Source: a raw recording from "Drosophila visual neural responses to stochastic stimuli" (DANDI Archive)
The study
The authors image neurons of the motion-detection circuit in the optic lobe of living fruit flies during visual stimulation. They alter ion channel expression in single cell types to ask how the timing of excitatory and inhibitory inputs relates to the speed tuning of motion detection.

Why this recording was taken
It is one of many from control and manipulated flies, collected to measure visual responses of individual cell types. This female fly overexpresses the potassium channel slowpoke in Mi1, a medulla neuron that excites the direction-selective T4 cells. Mi1 carries GCaMP6f, brighter when calcium rises (excitation 930 nm). One grayscale fluorescence panel. The clip is an excerpt (raw frames 7241-8020 of 11576), 0 to 59.69 s, 195 frames, about 0.31 s apart, assuming the stated 13 Hz rate. Four raw frames are averaged per frame, with 1 px smoothing and fixed contrast, so fast changes are blurred. Frames appear already motion-corrected, and 254 strongly shifted raw frames were moved back: black margins and jumps can be artefacts. Horizontal stripes or uniform flicker are probably stray stimulus light. What was shown and when is not stored; scale and orientation are unknown. It was not chosen for its content and may be uneventful.

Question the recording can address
Does Mi1 fluorescence change over this minute and, if so, where and when, as distinct from movement or stray light?

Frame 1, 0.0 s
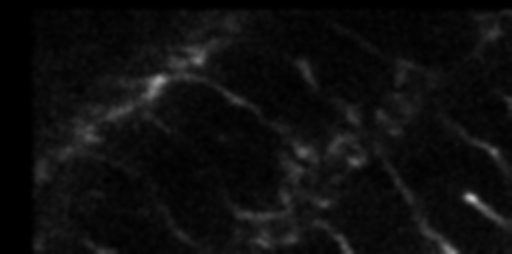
Mi1 is a columnar neuron of the fly medulla, with about one cell for each point in visual space. Other work shows that photoreceptors release histamine in light and hyperpolarise the lamina neuron L1, so glutamate release onto Mi1 dendrites in layers M1 and M5 falls. ON responses of Mi1 need the glutamate-gated chloride channel GluClα, but removing it from single cell types spares them and GABA receptors also contribute, so the sign inversion is shared among several synapses rather than being one synapse's work [PMC6845231]. Mi1's thin axon carries the ON signal from M1 and M5 to M9-M10, where acetylcholine excites T4 dendrites. T4 compares this input with delayed or inhibitory ones to compute motion direction.

Here Mi1 carries extra slowpoke, a potassium channel opened by calcium and depolarisation, which probably hastens repolarisation and may shorten the calcium response. GCaMP6f will report that calcium, not voltage itself.

At this moment Mi1 shows only modest fluorescence: thin neurites cross largely dark tissue, with brighter swellings along them and a cluster of patchy, partly ring-like profiles where several fibres converge. These are probably axon segments and arbor varicosities cut by the optical plane, but their medulla layers cannot be assigned. Brighter spots may hold more calcium, more indicator or simply more neurite in focus, so this frame is a baseline for comparison and does not show whether Mi1 is at rest or responding.

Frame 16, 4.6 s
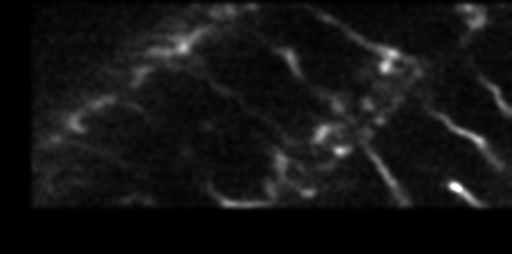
Several neighbouring Mi1 neurites may be entering a shared calcium rise. The axons lead: the isolated bright axon, the thick axon and the axon leaving the convergence zone all step up between 2.5 and 2.8 s. Varicosities in the zone follow from about 3.4 s, and by 4.6 s they have roughly doubled while the arbor at the far end has tripled. The tissue between them lifts only slightly, which argues against uniform stray light as the main cause. If this is calcium, the simplest cause would be an ON input reaching several columns at once, with depolarised Mi1 membranes opening voltage-gated calcium channels. Faint horizontal stripes, probably stimulus light reaching the detector, first appear at about 4.3 s, so most of this rise began before that light did.

The rise is not shared by every neurite, however. The long fibre running into this zone from the bright band of arbors was clear at first but is now faint. Its column could be receiving a different input, but the tissue is also displaced and profiles sharpen as they brighten, so a change in depth probably contributes by bringing some neurites into focus and losing others. The calcium rise therefore remains tentative, and this interval cannot show what extra slowpoke does to it.

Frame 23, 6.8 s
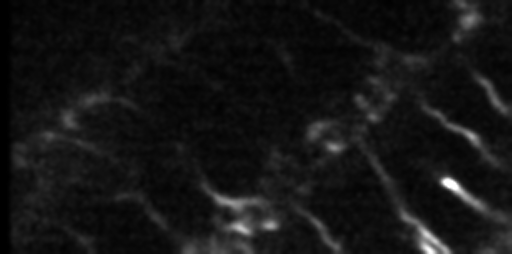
Mi1 fluorescence falls unevenly. The upper arbor band fades from 4.9 s. The arbor at the far end of the zone, reached by its own incoming neurite rather than by the long fibre, holds until about 5.5 s and then halves by 6.2 s, as does the arbor next to it. GCaMP6f unbinding as Mi1 clears calcium could produce a decline at this speed, and extra slowpoke would be expected to favour repolarisation, but a change of depth explains more of the pattern. As those arbors fade, an arching neurite at the lower end of the same band sharpens and a thick axon resolves into two parallel strands, while a nearby bright axon and the lowest arbor cluster remain strong. This weakens the earlier case for a shared calcium rise, since the 4.6 s peak also coincided with a large displacement.

The "convergence zone" is better read as a row of repeated arbors, several with an axon leaving it. That fits neighbouring Mi1 columns arborising in one medulla layer, though which layer remains unknown.

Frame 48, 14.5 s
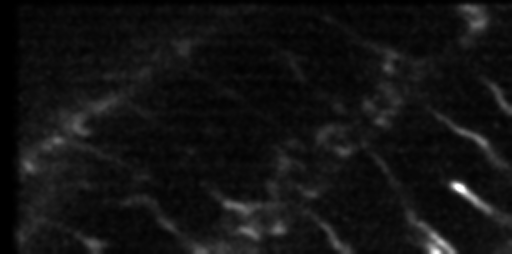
One Mi1 arbor now gives the better candidate for a local calcium change. The lowest arbor cluster first brightens by about 70% between 7.7 and 8.3 s without changing outline or place, stays bright to 9.5 s, falls by more than half by 12.0 s, almost disappears at 13.2 s and recovers to about half its peak by 14.5 s. Faint stripes, probably stimulus light reaching the detector, are present until about 9.2 s, absent while the arbor is dim and back by about 14.5 s. The arbor may therefore follow the stimulus, with calcium entering while its patch is stimulated and being cleared afterwards.

At 13.2 s the ring-like arbor, arching neurite and paired strands look much as they did at 8.0 s, so the tissue had returned to nearly the same plane, yet this arbor had lost more than half its brightness. The isolated bright axon also dimmed, while the axon above it brightened slightly. Such independence would suit columns viewing different parts of a stochastic stimulus, although a local tilt in depth remains possible.

The brighter upper band and split axon tip at 10.5 s are not a response, because averaging displaced tissue doubled the profiles. The band's return at 14.5 s likewise accompanies a shift in position. Nothing here isolates an effect of slowpoke.

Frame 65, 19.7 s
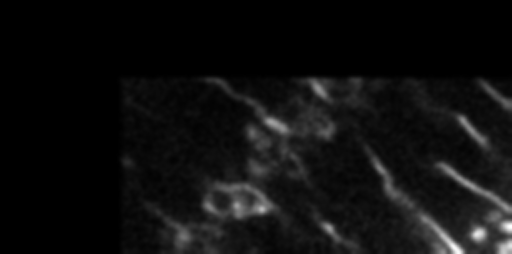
Mi1 now gives its strongest evidence so far for a shared calcium rise. Between 15.4 and 16.3 s the lowest arbor cluster and the ring-like arbor next to it double, the split axon triples, and the middle arbor and isolated axon brighten too, the latter by about 70% after a dip at 15.4 s. Outlines and spacing nearly match those at 14.5 s, and the dark tissue lifts only slightly, which argues against stray light as the main cause. The lowest arbor peaks at 16.9 s. Faint stripes of probable stimulus light are present throughout the rise, so ON input to several adjacent columns is a reasonable cause, with calcium entering as Mi1 depolarises. The upper band changes shape, so a small depth tilt remains possible.

The later decline cannot be timed securely, nor related to slowpoke: at 17.2 s displaced tissue is averaged into doubled axons, and by 17.8 s the plane has changed. The far arbor's large brightening by 18.8 s accompanies that change. The new plane is informative anatomically. At 18.8 s a neurite runs from the upper band into the arbor row, and axons continue beyond it. A row with neurites on both sides suits M5, though M1 with cell-body fibres is possible. The large shift at 19.7 s brings new bright profiles into view, which are not a response.

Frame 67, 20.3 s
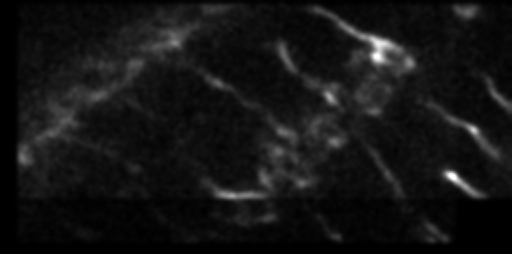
Mi1 shows no identifiable calcium response here, but its columnar layout becomes clearer. As the brain moves back, thin, roughly parallel neurites extend from the upper band toward the arbor row, with axon segments continuing beyond it. At 19.7-20.0 s, bright rounded profiles lie farther along the axons' course. They are probably terminal swellings in M9-M10, where Mi1 contacts T4, though continuous connections are not visible. This strengthens the M5 reading of the row and suggests that the upper band is M1.

The brightest arbor and its incoming neurite at 20.3 s were outside the field just before, so they cannot be called newly active. The isolated axon is brighter but shows a shorter segment because the margin cuts off its farther part, so its brightness alone cannot distinguish calcium entry from a change in depth. The double-ringed lowest arbor appears cut and dim across a straight seam, where averaging included blank margin. That loss therefore says nothing about repolarisation or slowpoke.

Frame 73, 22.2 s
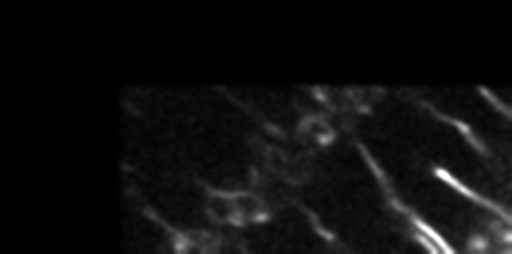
Several Mi1 axons probably take up calcium together here. Between 21.2 and 21.5 s the isolated axon brightens by almost half in place and stays bright to 22.2 s, while the middle arbor, the axon leaving it and the axon at the far edge each gain about a quarter. A joint gain in an arbor and its own axon fits depolarisation spreading through one cell. The rise is not uniform: the arbor beside the middle one, nearer the lowest arbor, and the long neurite reaching down from the upper band fade. Columns viewing different patches of the stimulus could diverge like this, but a small depth tilt could also bring some neurites into focus and lose others, so calcium remains tentative. No stripes of stimulus light accompany this rise. The axon's deep dimming at 20.6-20.9 s came from averaging blank margin, not repolarisation.

At 22.2 s the axon runs on toward rounded swellings, which are probably the M9-M10 terminals that contact T4. The lowest arbor is whole again, confirming that its cut appearance was an artefact.

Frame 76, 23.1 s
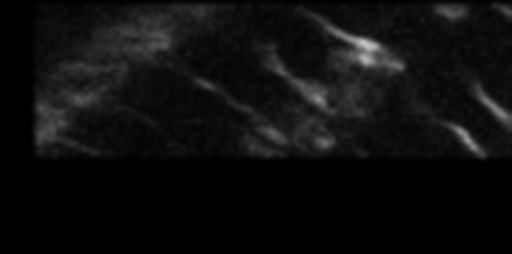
The isolated Mi1 axon may be losing calcium, ending the rise suggested at 21.2-21.5 s. It dims strongly between 22.2 and 22.5 s while still almost in place, as do the split axon and the middle arbor, whereas the axon at the far edge and the lowest arbor hold nearly steady. A fall this fast fits GCaMP6f unbinding as Mi1 repolarises and calcium channels close. However, the thin upstream part of the axon above also drops out as its distal part sharpens, so tissue was probably already tilting in depth. Slowpoke's contribution cannot be separated from either.

The further dimming at 22.8 s comes from averaging two positions with blank margin, and by 23.1 s the isolated axon is outside the field, so its recovery cannot be followed. Three roughly parallel neurites now reach from near the diffuse upper band to separate arbors, supporting neighbouring columns linking probable M1 to M5. The brightest arbor was mostly outside the field before, so it is not a demonstrated response.

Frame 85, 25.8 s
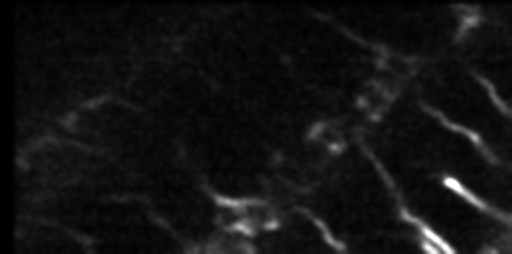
Mi1 activity may rise again at the end of this interval, but a change of depth explains much of it. The isolated axon, back in the field at 23.7 s, is already bright, so it recovered while out of view. It and several arbors dim modestly by 25.2 s. By 25.8 s, that axon, the split axon and the lowest arbor are all much brighter, the last two nearly twofold, while the dark tissue between them is not, which argues against stray light. Faint stripes, probably stimulus light, returned at about 24.3 s, about 1 s before this rise.

ON input to adjacent columns could open Mi1 calcium channels this quickly. However, the lowest arbor changes from a dim ring to a bright bar with an incoming neurite, the split axon again shows two strands, and arching neurites replace the diffuse upper band, so the plane has moved. The isolated axon, least altered in outline, is the better calcium candidate.

The arbor that was brightest at 23.1 s becomes a faint mesh as the neurites from the upper band fade. This fits neurites leaving focus better than repolarisation, and slowpoke's effect remains unresolved.

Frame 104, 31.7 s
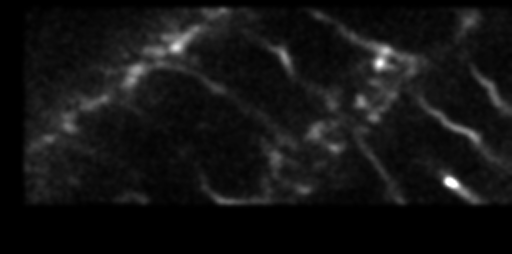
Mi1 columns probably share a brief calcium rise here and then diverge. Between 26.8 and 27.4 s the lowest arbor, isolated axon, split axon and the axon above the isolated one brighten together, the lowest arbor by more than half, with outlines almost unchanged and the tissue between still dark. Faint stripes of probable stimulus light are present, so ON input to several columns is a reasonable cause. By 28.9 s the two axons are still bright, though the split axon flickered in between, but the lowest arbor has lost more than half its peak. Neighbouring columns viewing different patches of the stimulus could diverge like this, with small focus changes still possible.

The stripes end near 29 s and most Mi1 profiles are dim at 29.8 s, including the isolated axon. By 30.8 s the probable M1 band, the neurite descending from it and the farthest M5 arbor brighten at nearly the same positions, and by 31.7 s the rise is stronger and includes other arbors. Depolarisation along whole columns could raise calcium in both layers together. However, the long M1-M5 neurites were almost absent until 28.9 s, so tissue moving into focus must contribute. At 31.7 s the lowest arbor is cropped, so neither its activity nor any slowpoke effect can be judged.

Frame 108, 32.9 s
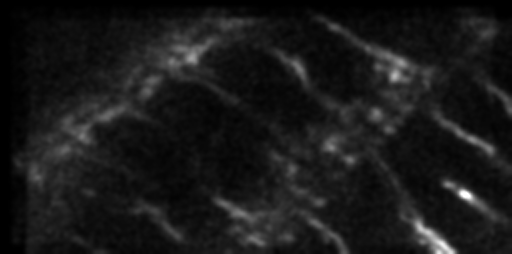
Several Mi1 neurites dip together for about half a second, one of them more than the rest. The long neurite descending from the probable M1 band, bright at 31.7 s, fades through 32.0 s and is faint by 32.3 s. Over the same time the isolated axon loses about a fifth and the axon at the far edge about two fifths, while the far arbor hardly changes and the row keeps its place and outline. Repolarisation as several columns' patches darken would close calcium channels and could act this fast, but thin neurites are also the first to leave focus in a small tilt. By 32.6 s the axons have largely recovered and the long neurite partly so, so a lasting loss of calcium in one column is not supported.

At 32.9 s the lowest arbor and a bright, two-stranded axon come back into the field with the tissue shift; they are not newly active. The thin axon leaving the row runs into those strands. The extra spot beside the isolated axon's brightest point is probably a doubled profile from averaging two positions. No slowpoke effect can be isolated.

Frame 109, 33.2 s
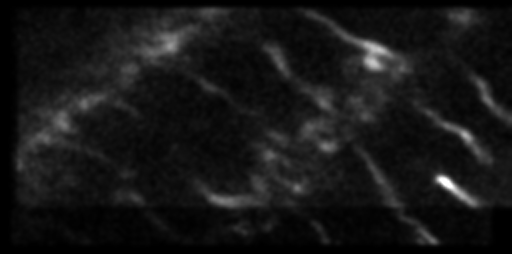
Mi1 shows no secure calcium rise here, because the brain has shifted again and most of the brightening can be explained without activity. The isolated axon now sits where its extra spot lay at 32.9 s, which supports reading that spot as a doubled profile. With less averaging across two positions, this axon and the far M5 arbor would look brighter and sharper even at constant calcium.

One arbor in the middle of the row does the opposite: its two rounded varicosities become faint, while varicosities of the neighbouring arbor persist and the axon leaving the row becomes clearer upstream. Repolarisation in that column could close calcium channels and dim it locally. However, a neurite below the M1 band sharpens at the same time, so a change in depth or in averaging is as likely. The curved bar at the lower edge of the row is the top of the lowest arbor with its incoming neurite; the rest of that arbor and the two-stranded axon are dim below a straight seam where blank margin was averaged in. Their loss says nothing about calcium clearance or slowpoke.

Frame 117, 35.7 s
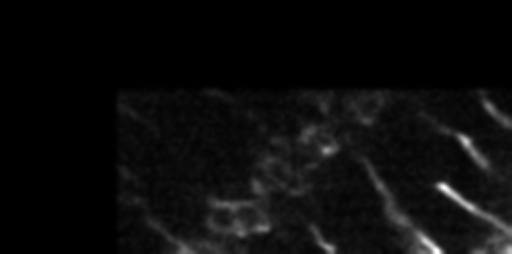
Mi1 activity probably falls slightly in some columns while another holds steady. From 33.5 to 34.8 s, with the tissue nearly in place, the axon leaving the middle of the row thins and fades and the isolated axon dims modestly. The brightest varicosity of the far M5 arbor persists, so fading indicator or stray light is unlikely. Repolarisation in those columns could reduce calcium entry, but a thin axon slipping out of focus would look similar.

The axon's brighter, thicker appearance by 35.7 s is not a secure recovery. As the brain shifts, the axon above the isolated one loses its upstream part while its distal part sharpens, repeating the depth-tilt pattern of 23.1 s. The far arbor, most of the M1 band and the upper parts of the M1-M5 neurites have left the field, so their absence does not report calcium.

The lowest arbor returns as paired loops, with the former curved bar as their upper edge. Slowpoke's effect remains unresolved.

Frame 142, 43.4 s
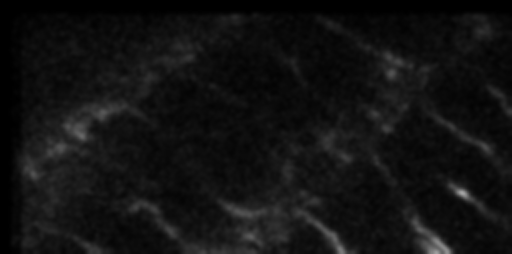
Neighbouring Mi1 columns probably diverge in calcium here. The lowest arbor brightens from 36.9 s with peaks at 37.8 and 38.8 s, then is dim by 40.9 s, when the middle arbor and the axon leaving it are about twice as bright as at 39.1 s. The row and the isolated axon stay almost in place, and a joint rise in an arbor and its own axon fits depolarisation spreading through one cell. Columns viewing different stimulus patches could alternate this way, although small varicosities between them also fade, so some tilt is possible. Faint stripes of probable stimulus light end near 39 s, just before the lowest arbor falls, so its fall may mark the end of stimulation.

Between 41.5 and 41.8 s almost every profile brightens in place, from the M1 band to the axons, and most fade by 42.5 s. The dark tissue lifts too, so added light may contribute, but the neurites gain more, as a brief ON input to many columns would produce. A shift in position accompanies the fade.

The isolated axon dims strongly by 43.4 s. Repolarisation and calcium clearance could contribute, but its profile changes from a blunt, bright end to a thin streak as the M1 band blurs and the middle arbor loses definition, so depth change is likely. Slowpoke's effect cannot be separated.

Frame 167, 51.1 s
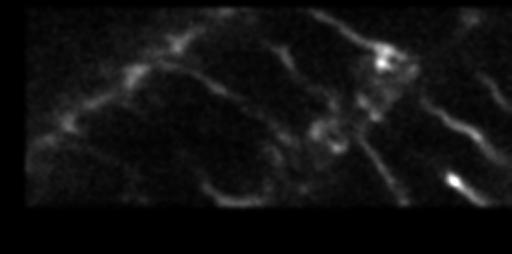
Two neighbouring Mi1 arbors now make one of the clearest rises of the recording. Between 45.2 and 46.2 s the lowest arbor and the arbor beside it each brighten about threefold with outlines nearly unchanged, while the middle arbor, the far arbor and the isolated axon hardly change. Stray light or a uniform shift cannot explain so local a rise. Faint stripes, probably stimulus light, began at about 44.3 s, so ON input to these columns, opening calcium channels as Mi1 depolarises, is the best reading. The M1 band thins as the tissue settles, so depth may add to it.

The two arbors then part. The one beside the lowest fades from about 47 s, while the lowest declines more slowly and is still bright when the stripes end near 49 s. Part of the far arbor and the split axon brighten to 48.6 s and the isolated axon flickers. Neighbouring columns responding to different stimulus patches could differ in this way.

The later exchange is less secure. By 51.1 s the lowest arbor's incoming neurite has dimmed as the M1 band and M1-M5 neurites return and the far arbor brightens with its own incoming neurite, so depth helps to select which columns are seen. The lowest arbor itself is cropped at 51.1 s, so neither its full decay nor slowpoke's effect can be judged.

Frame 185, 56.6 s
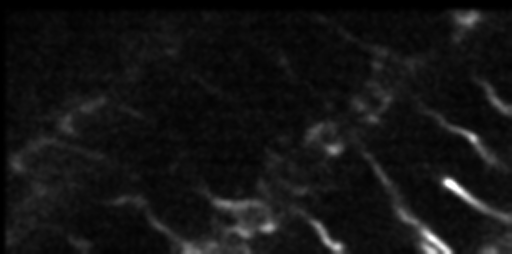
Several neighbouring Mi1 columns probably gain calcium together at the end of this interval. Between 55.7 and 56.6 s the middle and lowest M5 arbors, the axon beside the lowest arbor and the isolated axon brighten almost in place. The far arbor stays dim and the tissue between stays dark, so stray light is unlikely. ON input to those columns could do this by depolarising Mi1 and opening calcium channels, and faint stripes of probable stimulus light had returned by about 55 s, but the M1 arch also breaks up, so a small tilt remains possible.

Earlier the axons fluctuate rather than simply dim. The isolated axon falls at 51.4 s, recovers by 52.3 s and falls again at 52.9 s. The axon above it and the axon leaving the row follow the same course, peaking at about 52.3-52.6 s, while the far arbor changes less. Brief depolarisations shared by several columns could do this, as could small tilts. The isolated axon's deeper dimming at 53.8 s came from averaging blank margin.

From 53.8 to 55.7 s the far arbor, its incoming neurite, the M1-M5 neurites and most of the M1 band fade together as the brain shifts. Leaving focus explains this better than calcium clearance, repeating the earlier exchange between visible columns. No slowpoke effect can be isolated.

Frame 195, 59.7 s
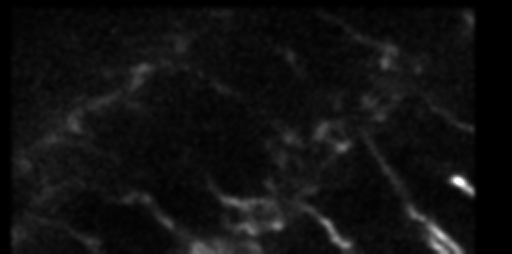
Many Mi1 columns probably lose calcium together here, then partly regain it. The lowest arbor, the axon beside it and the split axon first peak at 56.9 s. At 57.2 s an M5 arbor and its incoming neurite are still bright while the bend in the axon above the isolated one has already dimmed. By 58.8 s the isolated axon, the axons around it, the M5 row and the M1 band are all much fainter, almost in place. The isolated axon keeps its blunt tip, so lateral shift cannot explain this. Its fall comes in two quick steps, at about 57.5 and 58.8 s, with a plateau between, and many of the other profiles share them. Each step is fast enough for GCaMP6f unbinding, so darkening could have repolarised many columns twice. A shared depth drift, or a loss of collected light, would also dim everything.

The isolated axon and M5 arbors recover from 59.1 to 59.7 s. The M1 arch sharpens as the brain shifts, so focus contributes, and the distal axons are cropped. The minute offers plausible Mi1 calcium changes, and the stripes give a coarse guide to when stimulus light was present, but without knowing what was shown or a matched comparison with control flies, it shows no slowpoke effect.

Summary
Mi1 carries ON signals through the medulla to T4. Other work shows that brightening depolarises Mi1, raising the calcium that GCaMP6f reports [PMC6845231]. Here neurites from a probable M1 band run to a row of probable M5 arbors, and axons continue toward rounded swellings, probably M9-M10 terminals (clearest at 19.7-22.2 s).

Faint horizontal stripes, probably stimulus light, come and go with a 10 s period, present at about 4-9, 14-19, 24-29, 34-39, 44-49 and 54-59 s. The lowest M5 arbor brightens in each of these epochs, most strongly at 16.9, 27.4 and 46.2 s, and is dim in the gaps wherever it stays in view (13.2, 30.2, 41.2 s). The arbor beside it joins at 15.4-16.9 and 45.2-47 s. This fits calcium entering columns while the stimulus drives them and leaving afterwards. Axons also fluctuate within and between epochs. The M1 band, far arbor and long M1-M5 neurites instead brighten mostly when the brain has shifted, so depth governs much of what they show. How extra slowpoke shaped these signals is not visible.

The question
Yes, Mi1 fluorescence changes, and the lowest arbor and its neighbour give the best evidence for calcium. They rise two- to threefold within about 1 s at 15.4-16.3 and 45.2-46.2 s with outlines almost unchanged. At 26.8-27.4 s the lowest arbor and several axons rise together in place. Stray light is excluded as the main cause, because dark tissue barely changes while other arbors stay level. Movement is harder to exclude, because the brain's position also tends to follow the 10 s cycle. At the sideways positions most typical of the striped epochs, however, the lowest arbor is still two to three times brighter with stripes than without, though few unstriped frames share those positions. A control fly with a much steadier brain shows Mi1 columns rising several-fold in bursts of about 5 s with the same 10 s period, which supports a stimulus-driven response. Changes at 19.7, 32.9-33.2, 35.7 and 53.8-55.7 s mainly reflect movement, cropping or depth. The broad fall by 58.8 s could be shared depth drift or lost light. Without a calcium-insensitive reference, small tilts cannot be fully separated from activity.

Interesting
1. M5 arbors often look like rings or paired loops with dark centres (19.7, 35.7 s), and similar rings appear in a control fly. Mi1 may wrap unlabelled partners in each column's core. I am fairly confident of the shape, but not of the partners. Labelling L1 and other columnar neurons in a fixed stack would test this.

2. One axon divides into two close strands (6.8, 22.2, 25.8, 59.7 s). The strands recur while neighbouring axons stay single, so averaging does not explain them. They could be a branching Mi1 axon or two adjacent cells, and I cannot tell which. Sparse multicolour labelling would distinguish them.

3. The isolated axon is often brighter than its neighbours and keeps a blunt end at about the same place along its course. This could mean more indicator, sustained calcium, or an axon turning steeply through the plane. The brightness difference is fairly secure, its cause is not. A red structural reporter, a depth stack and receptive-field mapping would help.

